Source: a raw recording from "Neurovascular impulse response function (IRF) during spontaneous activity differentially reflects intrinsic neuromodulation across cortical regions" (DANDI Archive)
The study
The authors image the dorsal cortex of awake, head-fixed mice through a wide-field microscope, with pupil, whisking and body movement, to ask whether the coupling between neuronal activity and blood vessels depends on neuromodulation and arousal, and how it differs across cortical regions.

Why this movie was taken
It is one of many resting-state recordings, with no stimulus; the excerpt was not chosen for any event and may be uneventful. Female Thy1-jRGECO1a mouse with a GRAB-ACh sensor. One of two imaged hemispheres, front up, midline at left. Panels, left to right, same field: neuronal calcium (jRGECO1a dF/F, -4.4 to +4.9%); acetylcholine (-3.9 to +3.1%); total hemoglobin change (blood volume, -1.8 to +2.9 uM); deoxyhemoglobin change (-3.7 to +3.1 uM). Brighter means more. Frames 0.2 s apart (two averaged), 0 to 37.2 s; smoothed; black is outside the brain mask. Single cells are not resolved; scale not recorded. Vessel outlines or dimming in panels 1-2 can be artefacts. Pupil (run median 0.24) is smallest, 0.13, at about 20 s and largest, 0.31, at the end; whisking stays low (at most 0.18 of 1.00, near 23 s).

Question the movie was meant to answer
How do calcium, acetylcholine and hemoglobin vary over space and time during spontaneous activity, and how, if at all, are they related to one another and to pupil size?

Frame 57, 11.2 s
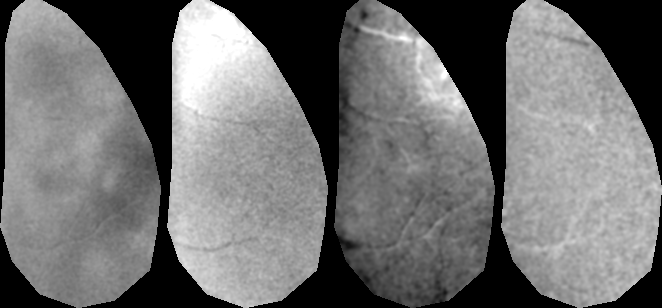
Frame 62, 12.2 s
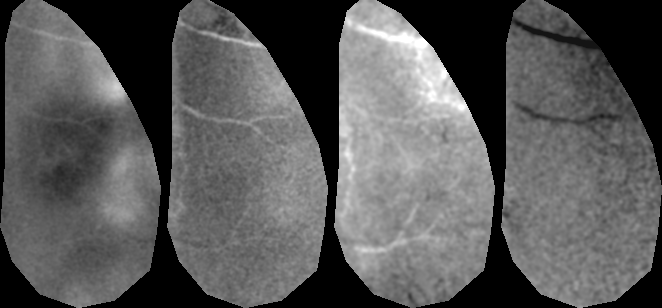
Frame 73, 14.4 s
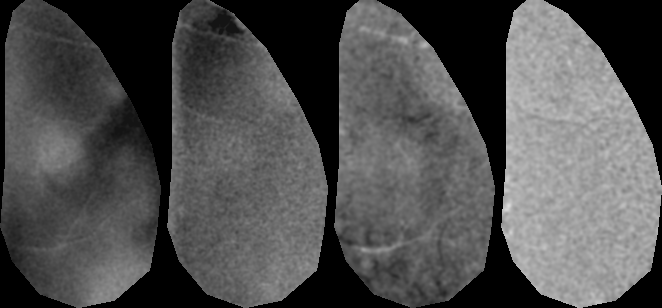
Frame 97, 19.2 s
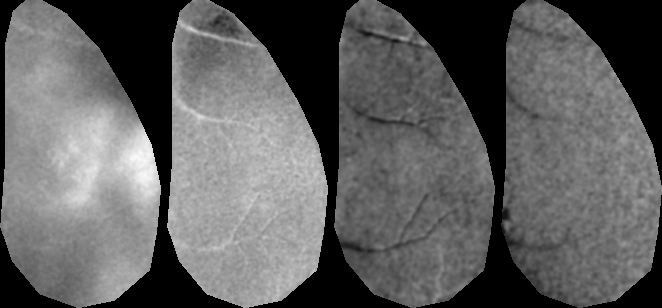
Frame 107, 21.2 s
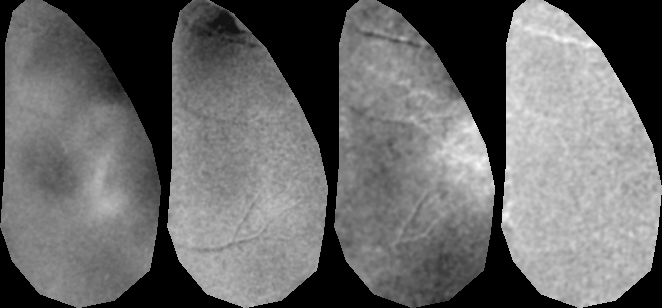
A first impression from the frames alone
Neighbouring cortical veins carry oppositely signed oxygenation at the same moment, apparently reporting which territory has just been active. Seen: at 11.6 s, after the anterolateral burst, the anterior vein is low in deoxyhemoglobin while the posterior vein is still high. At 22.4 s, after the lateral sensory burst, the middle vein and lateral branches are low while the anterior vein is slightly high. At 24.4 s the posterior vein remains low without the anterior one. At 35.0-35.4 s the anterior vein stays high while the middle vein turns low. Established: a vein pools blood from its drainage territory, and functional hyperemia washes out deoxyhemoglobin. Inference: the hemisphere-wide oxygenation swing is not strictly uniform. It contains territory-specific arrivals, and each vein could serve as a delayed readout of regional coupling that is less exposed to tissue signal crosstalk. A purely systemic pressure swing would not easily give opposite signs.

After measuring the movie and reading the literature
Brain-surface veins briefly carry opposite oxygen signals
In a resting mouse the large veins on the brain surface mostly change oxygenation together, but at a few moments, for a fraction of a second, one is above and another below its baseline, often after blood volume and nerve-cell activity have risen more on one side of the cortex than the other.

First, what is missing: image displacement could not be measured, drainage territories were not traced, and the source paper could not be read.

The three large veins crossing this hemisphere toward the midline swing together in deoxyhemoglobin (r 0.84-0.96). The reader noticed moments when they disagree, and these exist. Opposite signs beyond 0.5 uM fill 8 of 187 frames at five times, always anterior against posterior. Of the four moments named, 11.6 s (anterior -1.6, posterior +2.0 uM) and 24.4 s are truly opposite; at 22.4 and 35.0-35.4 s the veins share a sign and differ only against their flanks. The two halves of one vein never oppose in this movie, profiles across veins are symmetric, and the frames survive smoothing and re-centring. Above 1.0 uM only one frame remains.

The differences follow regional blood volume and calcium in this mouse. Anterolateral calcium, then blood volume, rises before the anterior vein falls at 11.6 and 17 s. Maps learned in one recording predict vein differences in the other (12 of 12 tests). With a fixed nearest-tissue rule, blood volume predicts 8 of 12 vein pairs across six movies and calcium 9 of 12. A global swing with free delays predicts only 4 of 33 opposed pair-frames, though it accounts for 59% of the middle-posterior difference.

Against this: event by event, blood volume had the predicted sign in 15 of 20 and calcium in 16 of 20 overlapping cases, not clearly above chance once shared times are merged (11 of 16 for blood volume). The rule failed for blood volume in rec_16123992 and rec_16124008, and 30.0 s here contradicts it. Removing 10-19 s leaves a calcium correlation of only -0.22. Opposition repeats in 4 of 5 other movies, 3 of 5 after re-centring.

Two inferences of the reader are not supported. 'Delayed arrival': veins match their flanks at -0.02 to 0.05 s lag. 'Less exposed to tissue crosstalk': vein and flank correlate at 0.97-0.99, and only the anterior vein keeps a remote component in both recordings. Blood volume and deoxyhemoglobin also derive from the same two light bands, so they are not independent.

Best reading, inferred, about 75%: a common swing plus regional functional hyperemia. Pial-vein washout after stimulation is in print (PMC7741035), as is the global-plus-local description (PMC4922613). What remains is brief, spontaneous vein-against-vein opposition in awake mice: a modest new case, best used as a caution against treating veins as interchangeable.

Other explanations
1. Systemic swing with fixed vein-specific gain and delay. Tested: a global signal with free weights at -1 to +1 s, per vein, predicts only 4 of the 33 opposed pair-frames in six movies (1 of 8 for A-P here). For it: it explains 8-64% of the variance of vein differences, and 59% for M-P in this movie and 64% in the same mouse's other recording, and A slightly leads P. So it explains much of M-P but not the A opposition. About 15% as main cause of the opposed moments.

2. Tissue signal beneath and beside the vein rather than blood from upstream. For: medial vein and flank r 0.97-0.99, lag -0.02 to 0.05 s; lateral-to-medial lag -0.00 to 0.09 s with flank almost the same. Against: medial half of vein A still follows anterolateral HbT after flank and global signals are removed (-0.59, -0.44 in the second recording). M and P show no such term here (p 0.05-0.79); in the second recording M follows anterolateral HbT and P lateral HbT, which for P is not its presumed own territory. Not excluded; about 45% that it explains much of the difference. It would leave the regional explanation standing but remove 'vein as readout'.

3. Motion. Against: symmetric profiles. Displacement itself untested. About 4%.

4. Processing or spectral crosstalk. HbT and deoxyhemoglobin come from the same two reflectance bands in this group's instrument (PMC11177117), so HbT-deoxyhemoglobin correlations are not independent evidence, and calcium can carry hemoglobin residue. HbT core-flank is positive in all three veins at 11.6 s while deoxyhemoglobin differs in sign, and calcium leads by 1-2 s, so unlikely alone; about 5%.

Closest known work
Nearest: PMC7741035 (opened, passages). Optical imaging, anaesthetised rat: after visual stimulation deoxyhemoglobin falls in pial veins and tissue from about 3 s, attributed to oxygenated blood in draining veins. Same mechanism. Left as new: awake, spontaneous, vein against vein with opposite sign.

PMC4922613 (opened, passages). Awake mouse visual cortex: hemodynamics = global (pupil-linked) + local; vessel pixels fitted differently from neighbours, left for later. Same framework; one wavelength, no veins compared.

PMC11931294 (opened). Awake mouse: large midline draining veins lose HbT early at locomotion onset. Blood volume, locomotion-locked, one draining-vein region.

PMC11177117 (opened, passages). Same type of imaging, no vein comparison seen.

PMC5206542: tried, not available, not used.

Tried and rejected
Gradient-template motion regression: ill-scaled, replaced by profile asymmetry.
Single-vein residual maps: clear for A, not for M (p about 0.41), weak for P.
Transport along the vein: lateral-to-medial zero crossing at 11 s (11.15 to 11.62 s) but simultaneous at 17 s, whole-clip lag at most 0.09 s with flank alike. Conduction claim rejected.
Calcium in rec_16123983 has a sharply bounded central disc, about x 15-105, y 120-205, of unknown origin; the two boxes of a check lie outside it. It lies inside the field used for calcium map prediction and nearest-vein calcium, so those calcium values for that movie are weaker evidence. Straight-edged regions occur in rec_16123994 and rec_16124008 maps.
Circular-shift p values on 28-37 s of oscillating signal are optimistic, and pairs within a movie are not independent.
Could projection, averaging or excerpting have made it? Two-frame averaging and 1.5 px smoothing blur and tend to hide opposition; contrast clipping shrinks it. The sign depends on the authors' baseline: centring leaves 8 of 8 A-P frames here but cuts rec_16123970 from 9 to 2. The excerpt was taken from the half-run of most variable pupil, so frequencies are not run-wide.

